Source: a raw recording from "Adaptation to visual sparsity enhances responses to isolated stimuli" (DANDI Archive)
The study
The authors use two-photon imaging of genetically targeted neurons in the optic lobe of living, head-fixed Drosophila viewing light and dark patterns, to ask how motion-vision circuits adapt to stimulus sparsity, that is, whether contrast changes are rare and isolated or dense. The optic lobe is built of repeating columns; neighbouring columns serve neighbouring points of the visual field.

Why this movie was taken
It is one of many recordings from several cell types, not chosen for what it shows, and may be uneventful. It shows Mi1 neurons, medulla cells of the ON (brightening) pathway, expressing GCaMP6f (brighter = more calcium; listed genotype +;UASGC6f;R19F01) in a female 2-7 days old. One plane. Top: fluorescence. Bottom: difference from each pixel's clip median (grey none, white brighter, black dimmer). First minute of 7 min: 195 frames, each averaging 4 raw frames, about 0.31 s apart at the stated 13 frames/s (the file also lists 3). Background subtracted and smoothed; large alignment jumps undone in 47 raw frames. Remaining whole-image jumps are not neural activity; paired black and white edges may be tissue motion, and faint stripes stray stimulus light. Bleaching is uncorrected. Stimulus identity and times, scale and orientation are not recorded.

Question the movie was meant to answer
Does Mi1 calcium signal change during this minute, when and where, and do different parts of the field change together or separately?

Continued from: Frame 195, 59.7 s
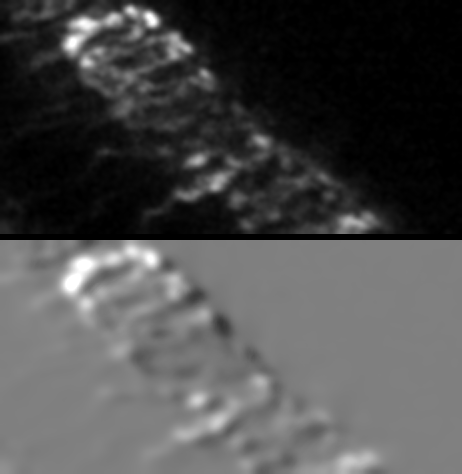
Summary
Mi1 neurons repeat about once per medulla column, so the band is a sheet of cells viewing neighbouring points. From other work, brightening reduces L1's glutamate release and Mi1 depolarises, relieved of inhibition through GluCl and parallel GABAergic routes [PMC6845231]; it admits calcium and excites T4 with acetylcholine [PMC8891015]. GCaMP6f reports that calcium, not the inputs behind it.

Shared calcium rose at 0.3 s and again at 4.3 s, and fell by 5.8 s. The sheet then alternated between broad and local responses. Upper columns led the broad ones at 7.1-7.4, 19.4-20.0, 31.7-32.0, 44.0-44.3 and 56.0-56.3 s. Lower columns led at 12.6-13.5, 25.5-25.8, 37.5-37.8 and 49.8-50.5 s. Much of the calcium usually cleared within about a second. In between, groups as small as one or a few columns responded alone, such as a lower strand at 14.8 and 33.5 s, an upper-middle group at 40.6 s and the far lower end at 58.5 s. Repeated recovery and redriving show that bleaching cannot explain these changes.

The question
Mi1 calcium clearly changes, and columns respond both nearly together and separately. Most of the sheet is raised at 13.2 and 32.0 s, whereas at 45.2 s it is largely back near its clip median. At 59.7 s the top strand is strongly raised while middle columns are flat or slightly low. Even broad responses are staggered: most of the sheet reaches half its rise in sequence over about 0.3-0.6 s, downward at 32.0 and 56.3 s and upward at 37.8 and 50 s.

The movie answers whether, when and where well. Tissue jumps blur small changes, lags are close to the frame interval, and without stimulus times the causes remain guesses.

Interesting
1. From 7 s on, broad responses come about every 6.1 s and strictly alternate direction, upper-led then lower-led, nine in a row. A pattern sweeping alternately in opposite directions is the likeliest cause. Mi1 cells in another fly's recording also alternate direction about every 6 s, at nearly the same times after recording began, which favours a shared stimulus over a rhythm of the sheet itself. The recurrence is secure, the stimulus's form tentative. Stimulus logs, receptive-field maps and faster imaging would test it.

2. Local responses can match broad ones. The upper-middle group at 40.6 s and the top strand at 59.7 s are as bright as in several broad responses and dimmer than in others, so this minute gives no consistent sign that dense activity weakens each column. Confidence is low to moderate, because focus and light level differ. Present identical brightening alone and with a surround, with a calcium-insensitive reference fluorophore.

3. Some local signals outlast their neighbours', as in the marginal pair at 9.8-11.4 s and an upper-middle varicosity at 34.2-36.3 s. The second rises and dips, which suits repeated drive; slower local calcium clearance could contribute to the first. Confidence is moderate for the persistence, low for the cause. Single-cell labelling with voltage and calcium imaging during brief local flashes would separate them.

